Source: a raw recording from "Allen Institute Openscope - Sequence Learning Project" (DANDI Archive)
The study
Head-fixed mice on a running wheel passively watch three 2 s natural movie clips (A, B, C) while four visual cortical areas are imaged by two-photon microscopy, to ask whether cortical neurons come to predict a learned sequence and whether this is common to several areas.

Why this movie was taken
It is one of many recordings, not chosen for what it shows and possibly uneventful. Training session, order A-B-C, repeats 116-126 of 500, one earlier training session on record. Awake female mouse 688425, 146 days old, Cux2-CreERT2;Camk2a-tTA;Ai93; anteromedial visual cortex (AM), 275 µm deep. GCaMP6f in upper-layer excitatory neurons brightens when a cell fires. Left: fluorescence. Right: same field as dF/F against each pixel's median in this clip, 0 to +87%; flickering speckle is noise. Single plane, 1.18 µm per pixel; 142 frames over 59.32 s, about 0.42 s apart, each averaging 4 raw frames, so fast events are blurred. Motion-corrected and smoothed; no bleaching correction. Clips run back to back: A starts at -1.2, 4.8, 10.8 s and about every 6 s to 58.9 s; B and C follow 2 and 4 s after each A. Mean running speed per 3 s is 26-38 cm/s until 12 s, then 3-28 cm/s.

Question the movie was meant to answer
Which cells change brightness, when, and is there any relation to the clips, the repeating sequence or running?

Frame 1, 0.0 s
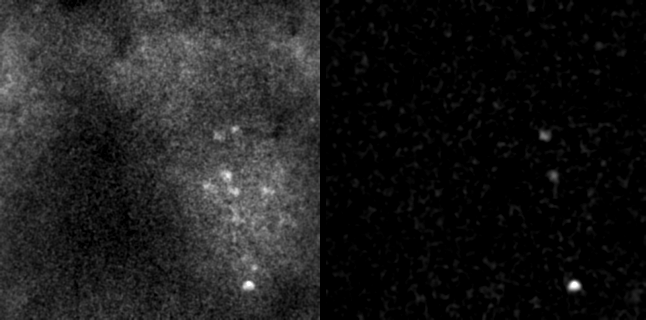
This is a patch of upper-layer cortex in AM, a higher visual area that in mice receives input from primary visual cortex and is also influenced by locomotion. Its Cux2-lineage excitatory neurons carry GCaMP6f: when a cell spikes, calcium enters through voltage-gated channels, binds the sensor's calmodulin and raises its fluorescence. Brightness then decays over some hundreds of milliseconds as calcium is pumped out, so each frame reports recent spiking, not single spikes. The experiment asks whether these cells merely respond to clips A, B and C or come to anticipate their order, with running as a competing influence on their gain.

Now the mouse is running fast, 1.2 s into clip A, and activity is sparse. One soma is strongly above its own median, so it has probably just fired a burst; two others, in the cluster of visible cells, are modestly raised, and a faint streak below one may be its dendrite or noise. Several neighbours are bright in raw fluorescence but flat in dF/F, which fits resting sensor signal rather than a current response. The broad dark zone shows no resolvable cells, probably from vessel shadow or weak expression, so its silence is uninformative. One frame cannot link any cell to A or running.

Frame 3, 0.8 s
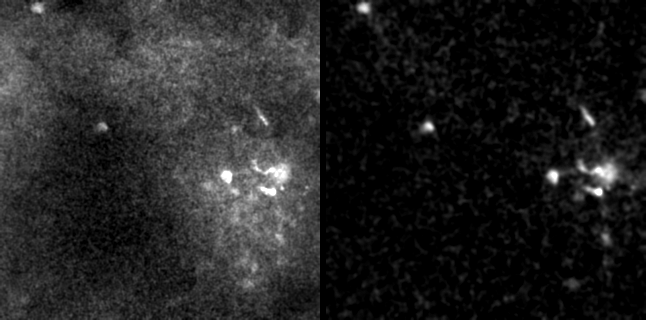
Activity has passed to a different set of cells. The first soma's calcium falls in steps, nearly to its median by 0.8 s, as expected if its burst ended and calcium was pumped out. Meanwhile thin processes, an adjoining diffuse patch and a small bright body beside them light up at 0.4 s and strengthen by 0.8 s. The processes are probably dendrites filling with calcium from back-propagating spikes or local dendritic spikes, and the haze an out-of-focus soma or neuropil. The modestly raised cluster soma also climbs sharply, while two distant cells appear only at 0.8 s.

The dendritic signal began before clip B, due at about 0.8 s, so B's onset did not start it; late A content, running or spontaneous input remain possible. Running could also shift the plane in depth, though the background looks largely unchanged. One new cell lies at the dark zone's upper margin, so that zone is not wholly unreadable, as I had implied.

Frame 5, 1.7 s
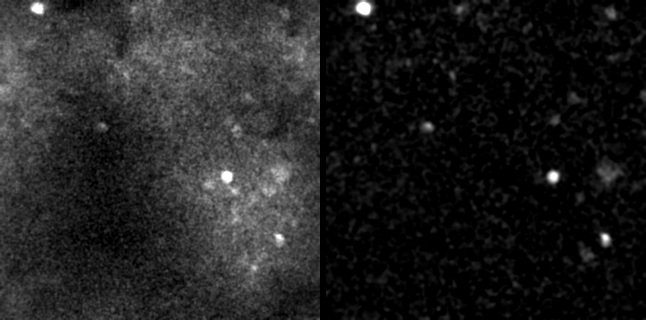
The dendritic event ends quickly while separate somata carry activity into clip B. The isolated process is gone by 1.3 s and those beside the haze have nearly faded, yet the haze outlasts them, still faint at 1.7 s. Calcium usually clears faster from thin dendrites, which have much membrane for their volume, so the haze may be a soma or thicker compartment, possibly of the same neuron. The small bright body faded with the processes, so it was probably a dendritic segment. A depth shift could hide thin processes, but steady nearby somata make that less likely.

The corner cell climbs through 1.7 s, suggesting continued firing. A lower cell, faint at 0.8 s, flares by 1.3 s with a short attached process, probably its dendrite, then eases slightly. The cluster soma stays high, while the dark-zone cell fades. The two risers strengthen after B's onset, but both were already raised around it, so a B response needs repeats.

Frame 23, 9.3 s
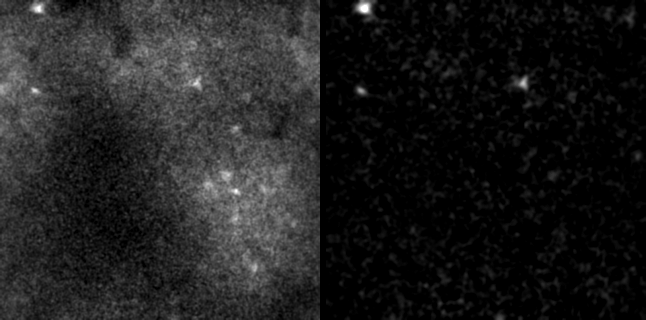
Part of the population now repeats its firing one sequence later. The cluster soma, strong from late A into B in the first cycle, is silent by C's onset at 2.9 s and still silent at 5.5 s, early in the next A. It fires strongly from 6.3 s, about 0.5 s before B, stays high at 8.0 s, and is nearly back to its median at 9.3 s, in C. The haze and small body beside it also return at 6.7 s. The tightest repeat is a cell at another edge of the field: flat through A and early B, it fires late in B in both cycles (2.1-2.9 and 8.0-8.4 s), roughly 1.3 s after onset. The corner cell fires in B and is active into C in both cycles, although in the second it drops before a new burst at 9.3 s. A small angular cell, probably pyramidal, is active during both C clips (4.2 and 9.3 s).

Running stayed fast across both cycles, so speed alone poorly explains this on-off pattern. Late-B firing fits drive from late B content. Firing before B could be anticipation or simply a response to late A; with a fixed order, timing cannot separate them. The lower cell stays dark at 8.0 s, while a different neighbour flares. Two cycles remain thin evidence.

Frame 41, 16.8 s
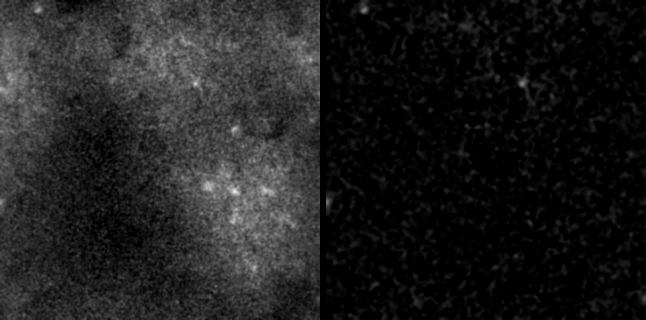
The two-cycle pattern only partly survives a third sequence. The cluster soma, strong from late A into B before, stays flat throughout, and the edge cell that fired late in the first two B clips skips this one. The corner cell, silent in mid-A and B, fires strongly in C (15.6-16.4 s), so it is variably active in B and C. The angular cell stays active through late C (10.5 s), but responds only weakly in the next C and is also faintly raised early in B.

Instead, different cells take turns: one near the edge in A (11.8 s), one above the cluster early in B (13.0 s), one at the dark zone's upper margin late in B (13.9-14.3 s), and one within the cluster from about C's onset (14.7-15.6 s). The first two are strong in a single frame, fitting short bursts with quick calcium clearance, whereas the cluster cell stays very bright for about 1.3 s, so it probably kept firing. By the next A's onset (16.8 s), only remnants persist.

Running dropped to about 11 cm/s at 12-15 s and then recovered to about 28 cm/s, while the cluster soma stayed silent throughout, so lower gain alone explains little; variable responses to the repeated clips are more plausible.

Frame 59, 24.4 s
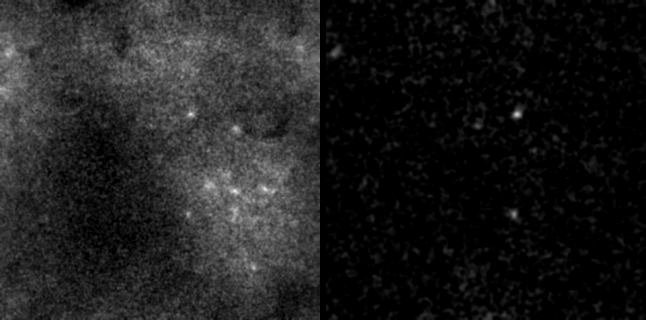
A clip-locked cell and a late-B group emerge here, around a brief joint burst. A soma low in the cluster fires very strongly at 17.2 s, about 0.3 s into A, loses its calcium by 18.5 s, stays silent through B and C, and fires again at 23.1 s, at almost the same moment of the next A. That repeat fits drive from early A content, with a different cluster cell joining more weakly in mid-A both times (18.1 and 24.0 s).

Around B's onset and just after (18.9-19.4 s) the population fires together: one cell at the field edge, already slightly raised at 18.5 s, becomes very bright, and several somata in and below the cluster and others further away are also up. Shared visual drive or a network-wide rise in excitability could recruit them. Late in B (20.2-20.6 s) the edge cell that fired late in the first two B clips returns, with a small neighbour and the cell below the cluster, so late B content gains support as their drive. One cell beside the dark zone then fires in C (21.9 s).

The mouse was running at about 26 cm/s during the joint burst, so that burst says nothing about slow running, and the resting somata hold steady within noise, which argues against a depth shift.

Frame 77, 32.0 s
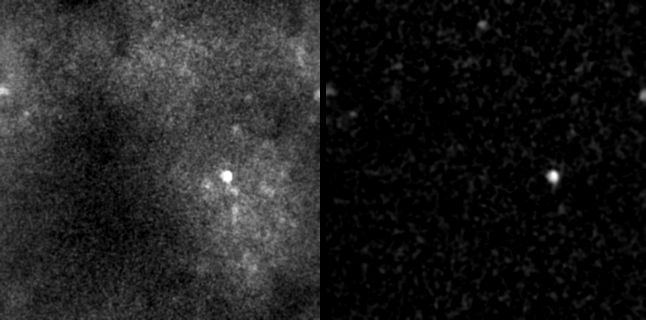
The population goes back to brief single-cell turns, and the joint firing seen early in B at 19.4 s does not return. At 25.7 s, 0.8 s into B, one cell near the edge fires very strongly with only weak company, including a faint rise of the late-B edge cell; by C's onset (26.9 s) a different lower cell is active. So shared drive from B, if it exists, recruits the population unreliably.

C (27.8-28.2 s) is nearly silent, apart from a modest rise in the cell beside the dark zone that also fired in the previous C. The A-locked cluster cell then fires for a third A running, reaching its peak at 29.9 s with a short process, probably its dendrite, so its link to early A strengthens although it starts slightly later. It is almost silent by 31.1 s and rises weakly again at 31.5 s, a second small burst in B. A lower cell bursts just before B, and from 31.5 s the cluster soma that bridged A and B in the first two cycles fires again, very bright at 32.0 s in mid-B with two weaker cells elsewhere.

Its return after three silent or near-silent cycles shows unreliable firing rather than loss of the cell from the plane.

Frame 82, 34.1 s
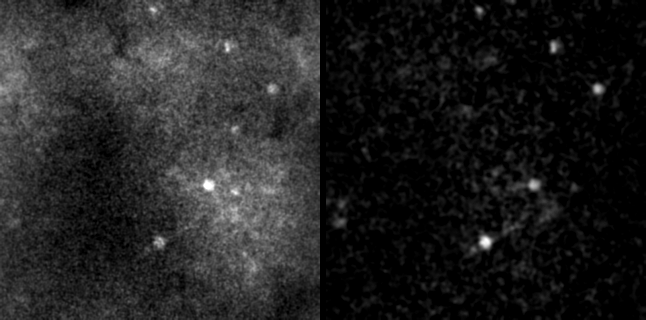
The population hands its activity over in two steps as B gives way to C. The cluster soma's burst collapses by 32.4 s and is gone by C's onset at 32.8 s, as expected when spiking stops and calcium is pumped out. Two cells far from the cluster then rise together from about C's onset, peak at 33.7 s and are fading at 34.1 s, so they probably fired over several frames. Neither is the small angular cell seen in earlier C clips: that cell lies a few tens of micrometres away and stays flat, so its C preference is not supported here. The pair's first faint rise falls so close to the onset that late-B drive or anticipation remains possible.

By 34.1 s, 1.3 s into C, three other somata light up. One at the dark zone's margin has a ring-like outline, fitting GCaMP6f excluded from its nucleus, and a faint streak toward the cluster, probably its dendrite. The cell across the dark zone that fired in the two previous C clips is faintly raised too. Haze around the cluster also rises, perhaps neuropil input.

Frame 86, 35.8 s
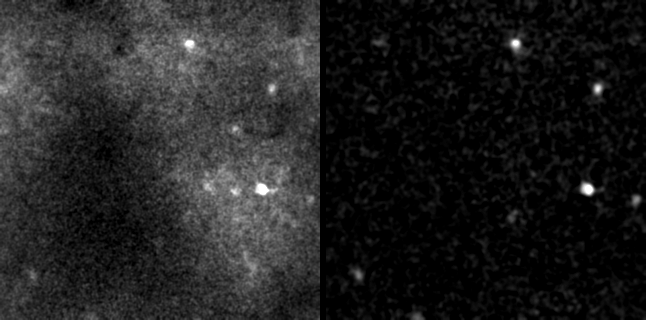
The population passes activity across the C-to-A boundary, with one cell bridging it. That soma, beside the dark patch away from the cluster, is raised at 34.1 s, stays strong from 34.5 to 35.3 s and is weaker by 35.8 s. Calcium from a single brief burst should have cleared sooner, so it probably kept firing from late C into A, starting at 34.8 s; this is not locked to one clip.

The cluster soma fades by 34.5 s. The streak and nearby haze also weaken, while the ring-shaped soma stays strong until it drops steeply by 34.9 s. This supports faster calcium clearance from a dendrite, although a small depth shift remains possible.

At A's onset few cells are active. An edge cell then fires by 35.3 s and decays, while a distant soma climbs and a cluster soma flares by 35.8 s with a short process, probably its dendrite. Such staggered starts fit different features within A, or spontaneous firing; this pass alone cannot separate them.

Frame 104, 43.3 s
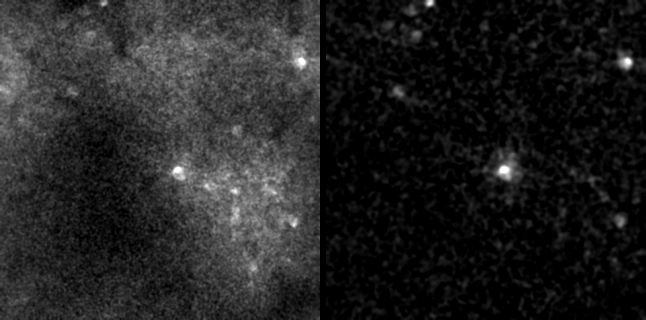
A new burst-firing cell emerges near B's onset as the population alternates between small active groups and near-silence. One soma at the dark zone's margin, beside the cluster, begins to rise at 36.6 s, about 0.3 s before B, peaks at 37.0 s, falls over the next second and is quiet until 42.5 s, when it again rises just before B and peaks 0.5 s into the clip (43.3 s). Because both rises start before onset, B itself cannot be the trigger; late A content, anticipation or spontaneous firing remain possible, and 'B-candidate' is only a label. Haze surrounds the soma both times, perhaps its dendrites, local neuropil or scattered light.

Its companions differ. A dark-zone cell fires from 37.0 to 38.3 s, suggesting continued firing, and the edge cell seen in B at 25.7 s returns about 0.5 s into both B clips (37.4 and 43.3 s). Other cells fire in C (39.5 s), including one inside the dark zone, so it holds readable cells.

The population is silent at A's onset (40.8 s), but the A-locked cluster cell then fires strongly at 41.2 s, about 0.3 s into A, and decays by 42.1 s. It skipped the previous A, so early A drives it unreliably.

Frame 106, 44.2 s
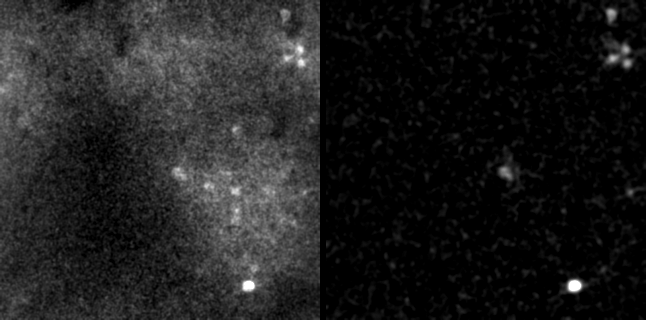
The population changes hands within B, and the late-B group seen at 20.2-20.6 s reassembles. The B-candidate at the dark zone's margin loses calcium in steps and is weak by 44.2 s, 1.3 s into B, as expected once its burst ends. Its haze fades with it, consistent with its own dendrites, scattered light or shared local input. The cells far across the field dim by 43.8 s, and a cluster-edge cell holds until then before dropping out.

The lower cell is flat at 43.3 s, strong at 43.8 s and brighter at 44.2 s, so it probably fired across both frames rather than once. It lies where a cell flared late in B at 20.6 s, so it is probably the same neuron following later B content, although several B clips in between failed to drive it.

At the field edge, the active cell weakens as two small neighbouring bodies and one further away brighten. The further one is the edge cell that fired late in B at 2.1, 8.0 and 20.2 s, and one of the neighbours also joined it at 20.2 s. Their shared return 1.3 s into B favours separate neurons driven by the same late B content over dendrites of one cell.

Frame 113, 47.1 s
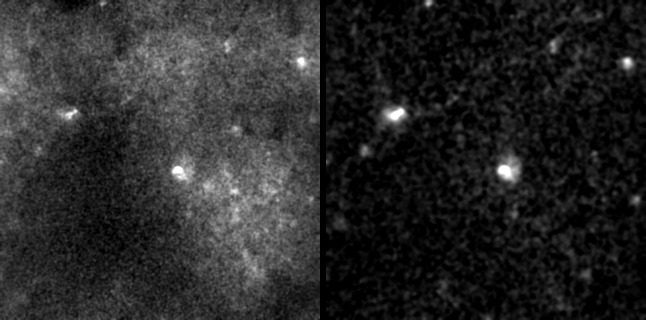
The population's late-B activity dies out as C begins, and a new pair of cells then carries firing across the C-to-A boundary. The cell below the cluster stays strong through 44.6 s, then loses calcium in steps and is faint by 45.4 s, so its firing probably stopped near C's onset (44.8 s). The late-B edge cell and its small neighbour peak by 44.6 s and drop out with it, leaving one body at that edge; the group thus ends with the clip, as expected if B drives it.

At 45.4 s, 0.6 s into C, a small elongated cell at the dark zone's upper margin fires as a thin process toward the cluster lights up, probably its dendrite. It is nearly silent at 46.3 s, recovers by 46.7 s and is strong at 47.1 s, suggesting two separate bursts.

The B-candidate rises at 46.7 s and is bright 0.3 s into A, so "B-related" was too narrow. Its haze returns with it, supporting a shared source. Both rises begin so close to A's onset (46.8 s) that late-C drive, anticipation and spontaneous firing remain possible.

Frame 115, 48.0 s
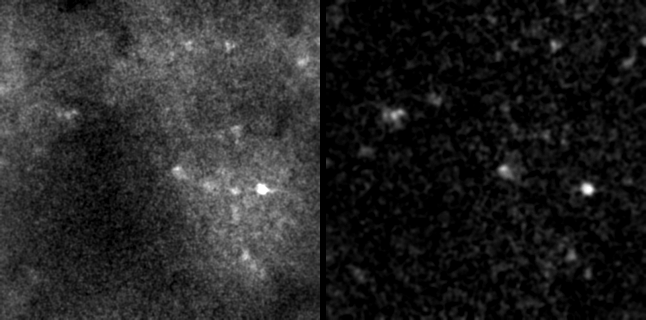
The population passes activity from the pair that bridged C and A to a brief group, then mainly to one cluster cell in mid-A. The B-candidate and the elongated cell lose calcium in steps through 48.0 s, as expected once their bursts end. The B-candidate's haze shrinks while its soma is still bright at 47.5 s, hinting at faster-clearing fine processes, although the soma may be too bright to compare fairly.

At 47.5 s, 0.7 s into A, the already active edge cell persists as several others flare, including a close pair below the cluster that could be two cells or parts of one dendrite. All weaken by 48.0 s.

By then a cluster soma flat at 47.5 s fires strongly with a short process, probably its dendrite. It is the cell that fired in mid-A at 35.8 s and more weakly at 18.1 and 24.0 s, about 1 s after onset each time, so it tends to follow mid-A content, though it skipped two A clips and also fired in C (14.7-15.6 s). The neighbouring cell that fired in A at 17.2, 23.1, 29.4 and 41.2 s is a different neuron and stays silent this time, so neither response is reliable.

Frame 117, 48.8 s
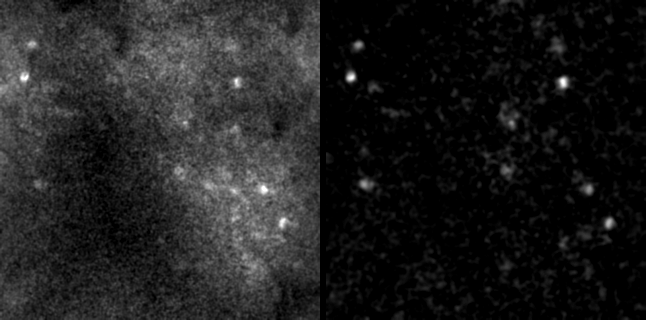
The population passes activity from one cluster cell to a scattered group just as A gives way to B, due at about 48.8 s. The cluster soma brightens slightly further at 48.4 s, so it probably kept firing, then drops steeply by 48.8 s as its burst ends and calcium is pumped out. The B-candidate keeps fading this time instead of rising just before B, as it had at 36.6 and 42.5 s, so any tendency to lead B is not dependable.

The new group does not start together. A cell inside the dark zone and one near the field edge are already raised at 48.4 s, while another edge cell, one above the dark patch and one below the cluster flare only at 48.8 s. Visual latency and sensor rise time leave little room for B to cause even the later flares, so late A content, anticipation or spontaneous firing are likelier. The mouse is barely running (about 3 cm/s), so fast running is not needed for this recruitment.

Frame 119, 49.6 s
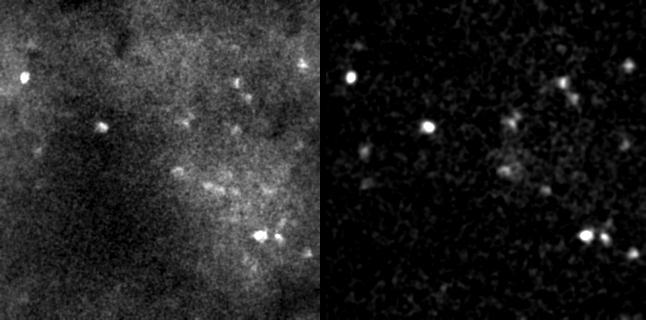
Early B now recruits the largest group of cells so far, added to several still active from its onset. The B-candidate at the dark zone's margin, nearly faint at 48.8 s, fires again by 49.2 s, about 0.4 s into B, then loses calcium by 49.6 s. It has now been active early in three consecutive B clips, but the rises at 36.6 and 42.5 s began before B and this one after, and it also fired in A, so B's onset is not its consistent trigger. Its haze returns and slightly outlasts the soma's peak, fitting a shared source but not simply fast-clearing dendrites.

A cell at the dark zone's upper margin climbs steeply through 49.6 s, probably firing over several frames. Below the cluster, one soma flares at 49.2 s and its close neighbour only at 49.6 s; the staggered onset favours two cells over one dendrite. The edge cell active since late A keeps firing, so B cannot have started it. The other edge cell, seen in B at 25.7, 37.4 and 43.3 s, rises more weakly at 49.6 s. With the mouse running at only about 3 cm/s, this recruitment cannot reflect a running-driven gain increase.

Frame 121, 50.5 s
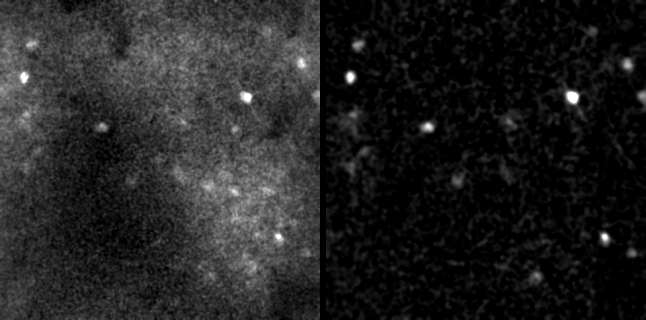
The population thins out in the second half of B, with early-B bursts ending one by one while a soma beside the dark patch ramps up. That soma is modestly raised at 49.6 s, stronger at 50.1 s and very bright by 50.5 s, so it probably kept firing at a rising rate. A faint streak below it may be its dendrite. Because the rise starts about 1.2 s before C (due at 50.8 s), C's onset cannot drive it; mid-to-late B content, anticipation or spontaneous firing could.

Below the cluster, one soma drops steeply and is gone by 50.5 s, while its neighbour peaks at 50.1 s and stays bright. Separate decays, after separate onsets, strengthen the case for two cells. The upper-margin cell stops climbing and weakens by 50.5 s, and the B-candidate and its haze fade, leaving its response confined to early B. Only the edge cell stays strong throughout. Weak new signals at 50.5 s could partly reflect a small depth shift.

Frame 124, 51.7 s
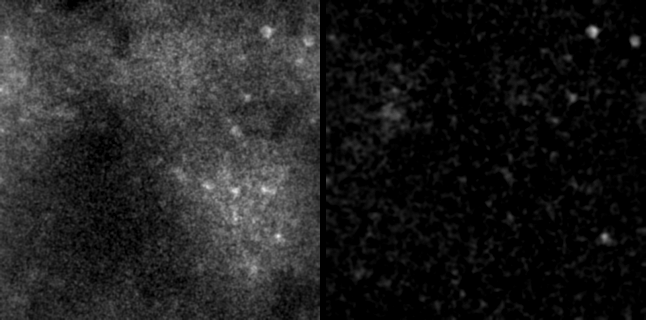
The population lets its late-B firing die out as C begins (50.8 s), and by 51.7 s only a small pair of cells has clearly replaced it. The soma beside the dark patch passes its peak by 50.9 s and fades through 51.7 s. Its ramp therefore stopped near the clip boundary, which fits drive from late B, though anticipation or a spontaneous burst would look the same in one pass. The edge cell and the upper-margin cell lose calcium over the same frames. The cell below the cluster fades more slowly, so it probably fired a little into C.

A cluster soma is raised at 50.9 and 51.3 s, then quiet: a short burst around C's onset. Two cells near the far corner brighten only at 51.7 s, 0.9 s into C, late enough for C content to drive them.

Near the opposite edge, weak bodies change from frame to frame and give way to haze, probably neuropil or out-of-focus cells, perhaps with a small depth shift.

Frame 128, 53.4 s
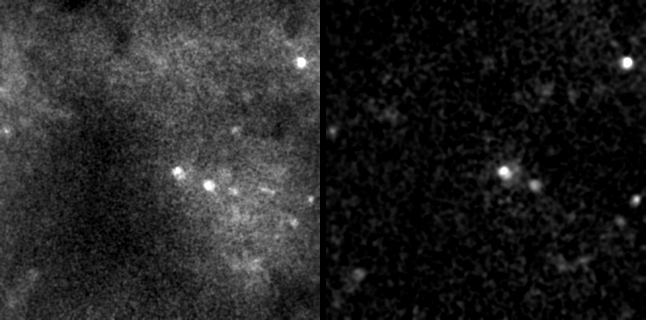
The B-candidate at the dark zone's margin dominates the population from late C into A, while most other cells stay quiet. It is near its median at 51.7 s, very bright by 52.2 s, still very bright through 53.0 s and clearly weaker by 53.4 s. A single brief burst should have cleared sooner, so it probably kept firing. Its haze rises and shrinks with it, again fitting a shared source.

This rise begins at least 0.6 s before A (due at 52.8 s), so A's onset cannot trigger it. After its rise just before A at 46.7 s, late-C drive or anticipation gains some support, but spontaneous bursting remains possible, and "B-candidate" now describes the cell poorly.

The two far-corner cells fade separately, one by 52.2 s and the other by about 53.0 s. By 53.4 s, 0.6 s into A, an edge cell, a cluster soma and another edge body flare. The edge cell is the one active early in B at 25.7, 37.4 and 43.3 s, so it is not A-selective. The other edge body had already fired 0.3-0.6 s into A at 11.4, 35.3 and 47.1 s, so early A content probably helps drive it.

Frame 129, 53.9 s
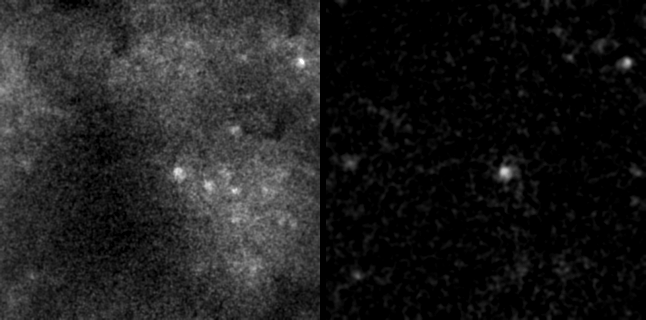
The population's early-A burst is already ending 1.1 s into the clip, and no strong new group replaces it. The edge cell that flared at 53.4 s drops steeply but stays clearly raised. The cluster soma is back near its median and the smaller edge body is almost gone, as expected if each fired briefly and then pumped calcium out. The smaller body is the edge neuron that fired about 0.4 s into A at 35.3 s and weakly at 47.1 s, so its brief early-A response now has some support. The brighter edge cell was also active in A at 47.5 s but fires more often in B, so its A firing says little about A.

The B-candidate fades more slowly than the cluster soma, and its haze lingers around it. Higher starting calcium or a few continuing spikes could explain this, so its activity spans late C to mid-A. Only faint signals appear near the edge cell and across the field, too weak to separate from noise.

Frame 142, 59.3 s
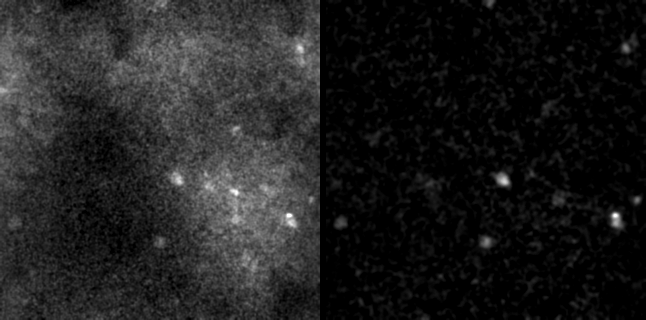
The population turns over through a full sequence and weakens the idea that B's onset drives the B-candidate. That cell loses its calcium by 55.5 s, 0.6 s into B, and is flat at 56.4 s, so it skips the early-B firing seen in three straight cycles.

The field edge holds at least three close cells, not one. A neighbour of the edge cell fires from 54.3 s, late in A, and stays extremely bright into B. The edge cell itself fades after A, then rises again 0.6 s into B (55.5 s), as in four earlier B clips, so B is its better-supported association although it fires in A too. A third cell joins by 56.4 s.

Most then fade, while two cells in or beside the dark zone rise in C (57.6-58.5 s), lingering into A at 59.3 s. The same two were raised about 1.2 s into C at 34.1 s, one only faintly, so late C content may drive them, though C clips in between left at least one silent.

At 59.3 s a soma fires about 12 µm from the B-candidate and without its haze, so it is probably an adjacent neuron. A cell beside the cluster, active in early B, seems to return with a new partner. Overall, activity is sparse and variable: some cells favour particular moments of a clip, but prediction is not shown.

